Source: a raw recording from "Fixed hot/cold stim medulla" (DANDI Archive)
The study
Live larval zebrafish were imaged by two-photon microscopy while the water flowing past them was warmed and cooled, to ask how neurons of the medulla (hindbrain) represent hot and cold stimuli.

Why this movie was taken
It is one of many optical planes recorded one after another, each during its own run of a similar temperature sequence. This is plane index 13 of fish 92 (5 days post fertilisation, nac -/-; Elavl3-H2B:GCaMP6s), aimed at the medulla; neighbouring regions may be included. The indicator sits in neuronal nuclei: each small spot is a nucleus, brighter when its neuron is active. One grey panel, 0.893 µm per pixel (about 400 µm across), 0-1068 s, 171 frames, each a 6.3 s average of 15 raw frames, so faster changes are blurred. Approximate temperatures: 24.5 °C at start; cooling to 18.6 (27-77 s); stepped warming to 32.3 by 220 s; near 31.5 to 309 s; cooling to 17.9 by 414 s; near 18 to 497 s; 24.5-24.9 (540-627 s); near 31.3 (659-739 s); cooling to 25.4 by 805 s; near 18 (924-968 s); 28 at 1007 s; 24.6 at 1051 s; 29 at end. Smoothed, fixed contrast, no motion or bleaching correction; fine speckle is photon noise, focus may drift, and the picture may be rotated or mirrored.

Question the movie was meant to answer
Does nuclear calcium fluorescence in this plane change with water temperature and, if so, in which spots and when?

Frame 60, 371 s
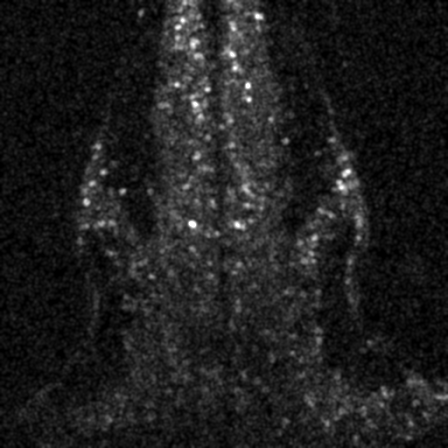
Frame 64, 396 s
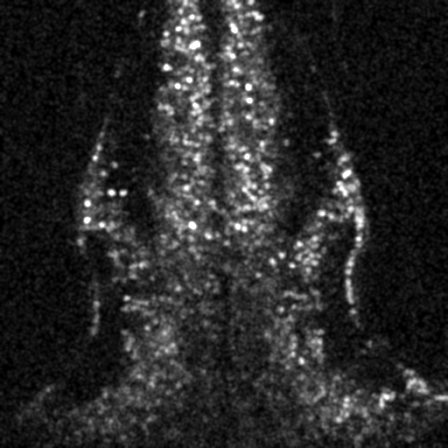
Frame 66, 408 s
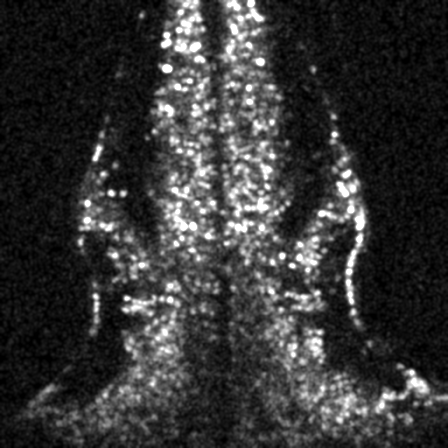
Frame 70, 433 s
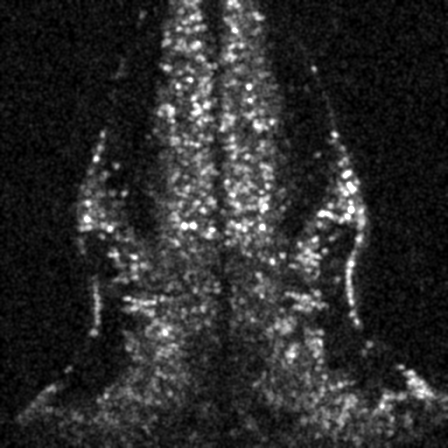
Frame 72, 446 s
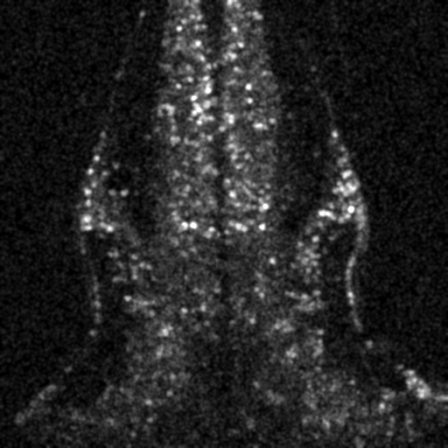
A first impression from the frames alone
A mirror-image pair of neurons is brightest when cooling begins from heat, suggesting dependence on thermal history. Frames: at 333 s, with the water still warm, this pair dominates an otherwise quiet field; it stays bright at 364-371 s. It does the same at 760-792 s, weakens by 823 s and is gone by 848 s. The same positions do not stand out at 57 s (cooling from neutral) or at 880 s (cooling from about 25 °C). They are weakly lit during the heat itself. In deep cold more members of the row join. Inference: these may be identifiable bilateral neurons driven by relief from heat or by cold relative to recent warmth, rather than by absolute temperature or departure from neutral. The notes treat the row mainly as active at both extremes.

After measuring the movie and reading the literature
Paired fish brain cells remember recent heat
In one larval zebrafish, a left-right pair of hindbrain cells stayed strongly active both times the water cooled after a long hot spell, yet stayed near background when the water cooled through similar temperatures without that hot spell first.

What is missing comes first. This is one fixed temperature sequence without tail recording, heat level and heat duration vary together, and the row was not found in a second fish. Cause and mechanism are therefore untested.

What is seen is clear. Two nuclei, one on each side of the hindbrain midline, stand out while water cools from about 31 °C. They are the strongest spots in the window in both episodes and rise and fall together (r = 0.95). They were active in 2 of 2 coolings from sustained heat and near background in 4 of 4 coolings from neutral or 28-30 °C, measured before deep cold. At 21.5-24.3 °C contrast is 0.5-0.6 after heat and 0.01-0.08 without it. Ramp speeds are similar, except one slower control.

The first reader's wording needs narrowing. The pair turns on during the hot plateau, before cooling; it steps up when cooling starts (4 of 4 cell-episodes). It is also strongly active in the cold, including cold reached from neutral, once water nears 20-21 °C. 'Brightest' cannot be judged, because the left cell is clipped. 'Relief from heat' alone does not describe it.

Temperature alone fails to predict the pair, whereas adding a one-minute memory gives cross-validated R2 of 0.55-0.66, a gain larger than 14 of 14 time-shifted controls. Against a separate cooling signal, adding rate to memory does not improve the fit, and 2 of 12 cell-episodes in planes 13 and 15 show no step at cooling onset. Persistent heat-triggered firing therefore remains the main rival; the fall after the second ramp stops, in 6 of 6 cells, argues against it in simple form.

Could the processing make this? Each frame averages 6.3 s, which blurs onsets by seconds but cannot create differences lasting tens of seconds. Contrast is fixed; clipping flattens peaks rather than creating them. Tissue drifts with temperature, yet at matched drift the difference exceeds tenfold. Axial movement is not measured directly.

The row repeats in plane 15 of the same fish (4 of 4 nuclei measured), possibly the same cells. Spots matching the time course number 16/224, 10/203, 3/245 and 0/177 in this fish's four planes, and 1/241 and 0/158 in two other fish, whose planes differ anatomically.

The record reports no result and no dataset paper was found. The nearest opened paper, PMC10310322, describes slow cooling-sensitive and nonlinear thermal neurons in larval zebrafish. What remains new is the heat-gated, both-extremes bilateral row. A decisive test is equal-length stays at 28 and 31 °C, identical cooling, shuffled order, tail recording and several fish.

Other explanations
1. Heat-triggered persistent firing with no cooling signal (15-20%). Against: steps up at cooling onset in 10 of 12 cell-episodes over planes 13 and 15 (t > 2), and falls 25-60 s after the second ramp ends in 6 of 6 cells. For: 2 of 12 do not step up (t = 0.4, 1.1, plane 15); already on in heat; the right main cell was already creeping up in the plateau (0.24 to 0.31); memory-only models fit as well as memory plus rate.
2. Release from warming-driven inhibition, or response to any fall below a hot peak (5-10%, may coexist). For: silent in warming ramps and starts only after warming stops. Against: no lasting onset after warming stops at 24.5 or 28.3 °C; 547-559 s brightening is field-wide.
3. Both-extremes cell plus calcium lag (<5%). Against: no dip in the roughly 70 s between heat and deep cold.
4. Focus, motion or display (<3%). Against: matched-shift bins, flat local background, silent neighbours. Axial shifts not reflected in y shift are not directly measured.
5. Motor, arousal or order effects (about 5%). Not testable here: no tail data in the movie, fixed order; the early 165-195 s control is also silent but slower.

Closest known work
Nearest: PMC10310322 (opened, passages): larval zebrafish thermal imaging with the same kind of nuclear indicator; finds neurons for absolute temperature, heating or cooling over slow timescales (forebrain), rate of heating (hindbrain), and highly nonlinear clusters. Same: zebrafish thermal cells with temporal receptive fields. Left as new: a bilateral hindbrain row active at both extremes, with the middle range gated by prior heat; not in the passages read.
PMC12151342 (opened, passages): zebrafish thermal mixed selectivity and behaviour; no such cell in the passages read.
PMC8374708 (opened, passages): mouse lamina I; cooling responses largely independent of baseline temperature, heating responses dependent on it. Same: history tested. Differs: cooling there is not gated by prior heat.
PMC11332243 (opened, passages): human paradoxical heat during cooling grows with thermal contrast; perception only.
PMC10624821 (not opened, abstract): fly ON responses independent of direction and absolute temperature.

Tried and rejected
A registration call failed on a software argument and was rerun. Drift as cause: rejected. Temperature-only and temperature-plus-rate models: poorer. Reverse screen (neutral or mild cooling above cooling from heat): 0 spots in planes 13, 15, 1 and fish 73, but 9 in plane 10 and 1 in fish 94. Mirror-partner counts not used (no chance level). The loose screen's shift null has heavy tails (max 28 main, 59 plane 15), so its counts are only supportive; template matching is stricter, but its template comes from the pair itself and all movies share one schedule, so its zero null shows stimulus locking rather than memory. Plane 15 cell (255,219) shows some response in the later neutral cooling (0.14). Outer row members checked in plane 13 respond mainly in cold.

